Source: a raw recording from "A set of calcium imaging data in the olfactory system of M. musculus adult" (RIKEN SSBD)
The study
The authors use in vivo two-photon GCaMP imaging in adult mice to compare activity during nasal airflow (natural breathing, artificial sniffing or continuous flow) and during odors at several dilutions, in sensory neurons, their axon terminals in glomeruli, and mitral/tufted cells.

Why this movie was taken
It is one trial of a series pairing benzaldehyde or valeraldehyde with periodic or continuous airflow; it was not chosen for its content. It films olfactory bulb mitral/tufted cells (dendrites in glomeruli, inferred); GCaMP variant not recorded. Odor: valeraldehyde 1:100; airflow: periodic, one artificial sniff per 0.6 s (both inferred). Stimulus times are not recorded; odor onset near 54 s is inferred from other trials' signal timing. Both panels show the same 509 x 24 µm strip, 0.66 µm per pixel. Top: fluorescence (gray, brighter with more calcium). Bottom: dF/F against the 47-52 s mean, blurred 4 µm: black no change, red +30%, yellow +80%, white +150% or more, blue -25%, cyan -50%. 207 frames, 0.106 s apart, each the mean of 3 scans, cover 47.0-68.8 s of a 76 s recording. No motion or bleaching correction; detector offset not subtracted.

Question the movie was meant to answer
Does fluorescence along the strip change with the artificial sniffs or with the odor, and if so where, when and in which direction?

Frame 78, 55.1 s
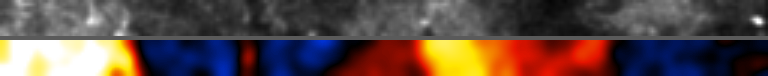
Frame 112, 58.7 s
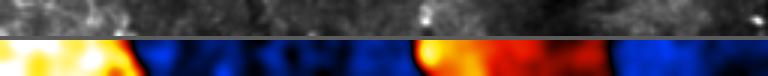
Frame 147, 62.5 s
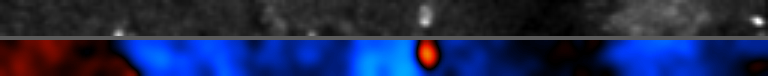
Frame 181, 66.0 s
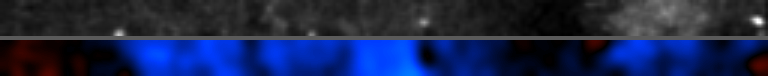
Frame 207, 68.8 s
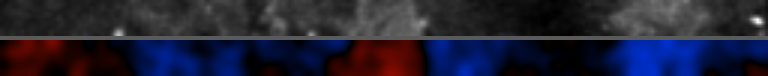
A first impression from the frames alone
A spot accumulates calcium over several sniffs and outlasts the odor by seconds while the adjacent middle glomerulus is silenced. Seen: the spot builds up during odor. At 61.3 s it stands near 70-80% while the late compartment beside it is back at its mean. It fades through 62.5, 63.7 and 64.4 s and is near its mean by 66.0 s. Over the same interval the middle glomerulus goes from about 35% below its mean to pulsing above it again at 65.6 s. From 65.6 s the above-mean area of the middle glomerulus extends to the spot. Inference: slow soma or dendrite calcium is the simple reading. The matching time course also allows a cell with persistent firing that helps restrain the middle glomerulus, but general recovery at the same time could produce the match by coincidence.

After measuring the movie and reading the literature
One small cell stays bright after odor ends
In both trials of one odor filmed at one site, a cell-sized spot between two smell-processing units brightens over several sniffs and fades over about five seconds afterwards; whether it causes the dimming of the unit beside it is untested, and most of the evidence speaks against that.

What cannot be tested comes first: there are no spikes, no cell marker, no silencing of the cell and only two trials of the odor, so cause and mechanism stay open.

In the olfactory bulb the tufts of output neurons fill glomeruli and single cell bodies lie around their borders. Between the middle glomerulus and the compartment to its right, valeraldehyde lights up one small oval, about 8 µm wide, with a brighter pole. Against both flanks its contrast climbs over about five sniffs (time constant 1.2 s) and levels off. After the odor, neighbouring neuropil loses most of its signal in about a second; the oval fades with a time constant of 2.3 to 2.6 s and is close to baseline after about five seconds. This holds in 2 of 2 valeraldehyde trials at the same pixel. In 0 of 4 benzaldehyde trials does the compact oval appear, although a weak response hidden by a nearby bright patch is not fully excluded. Drift, saturation, neighbour glow, averaging and blur do not explain it. The observation is confirmed, with one correction: the middle glomerulus is dimmed, not silenced, and keeps about half of its sniff modulation.

The simple reading is a juxtaglomerular soma with slowly clearing calcium. Whether firing continues is untested.

That the cell restrains the middle glomerulus has little support. The mirror-image time courses (r = -0.96 and -0.99) are nearly matched by the distant right compartment (-0.96, -0.96), and with the slow trend removed the correlation is near zero (-0.03, 0.11) or weakly negative by the contrast measure (-0.35, -0.22). The middle glomerulus is above its mean while the soma is brightest, and in 4 of 4 benzaldehyde trials it is suppressed without the oval. Two results go the other way. The middle glomerulus recovers by 70-96% on the soma's time scale while other suppressed compartments recover by 58% or less. It also declines during the odor as the soma builds, although its decline (0.7-0.8 s) runs ahead of the build-up. The restraint idea is thus unlikely but not excluded.

Both elements are known in kind: slowly decaying and slowly rising cells of the glomerular layer and mitral cells (PMC4219419), and suppression of responding glomeruli after odor (PMC13066794). Prolonged output-neuron excitation is also known (PMC6597857). What is left as new is one soma paired with one glomerulus's recovery in two trials. The source paper was not found, so whether it plots this cell is unknown.

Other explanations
R1. Continued firing after odor contributes to the slow decay, no causal role: about 25%, compatible with the best reading. For: near-linear fall. Against or neutral: soma calcium clears slowly anyway; the indicator is unknown. Not separable. Note that the small residual tail of the left neuropil (start 0.6 of a response of 5.5-6) has a similar tau, 1.74 and 2.67 s, so the cell differs by the size of its slow part, not clearly by its time constant.

R2. The cell, or cells like it, restrains the middle glomerulus: about 6%. For: matching recovery taus, selective recovery of the middle glomerulus, decline during odor; the detrended contrast measure is weakly negative in 2 of 2. Against: the middle declines before the soma has built up, is above its mean during peak soma signal, and is suppressed in 4 of 4 benzaldehyde trials without the oval (another mechanism could act there). No sharp spatial gradient toward the soma: early suppression is -0.40 to -0.46 across x 360-410. Between trials soma tau rises (2.28 to 2.63 s) while middle tau does not (2.83 to 2.60 s; within error, n=2).

R3. Artefact: about 3%. Under 1 px drift, unsaturated oval, flank-subtracted, repeats.

R4. Lingering odor: about 5%. Left and late neuropil lose most of their signal within about 1 s.

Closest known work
Nearest: PMC4219419 (passages opened). Two-photon GCaMP imaging in which tufted decays are fast and homogeneous, glomerular interneuron decays are heterogeneous and significantly slower, and some mitral and interneuron responses to 15 s odors rise and decay slowly or keep increasing. Same: slow-building, slow-fading cells. Differs: no artificial sniffs, no comparison of one soma with the neighbouring glomerulus after odor.

PMC13066794 (passages opened): glomeruli that respond to odor (M/T dendrites) are suppressed after offset; post-odor patterns persist for seconds. Same: after-suppression. Differs: no soma.

PMC6597857 (passages opened): artificial inhalation; prolonged M/T excitation often longer than the 4 s between sniffs. Differs: no neighbour suppression.

PMC3578271 (passages opened): juxtaglomerular ON, OFF and inhibited responses, cells mostly within 20 µm of the glomerulus. Differs: no slow after-trace in the passages read.

Left as new: only the pairing of one such soma with one glomerulus's recovery, in 2 trials.

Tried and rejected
Neighbour glow: rejected by flank subtraction and by persistence after the neighbour is dark. Drift: under 1 px. Saturation: oval 0%. The 3-scan averaging, 4 µm blur and dF/F normalisation could not produce it: it is seen in the gray panel at one place for over 40 frames and repeats in 110; blur does enlarge the dF/F spot, and single-plane imaging cannot identify the cell. The excerpt ends at 68.8 s, so in 110 the last part of recovery is cut. Whole-strip search for slow residues: only this object in 2 of 2 valeraldehyde movies (0.184, 0.186; MAD SD 0.007); other residues found in benzaldehyde, so the search can detect them. Free-offset fits for the middle glomerulus were unstable. Loss of sniff modulation in the soma after odor is not a clean result: 0.04-0.06 early, but 0.09 at 1.66 Hz later in 111.

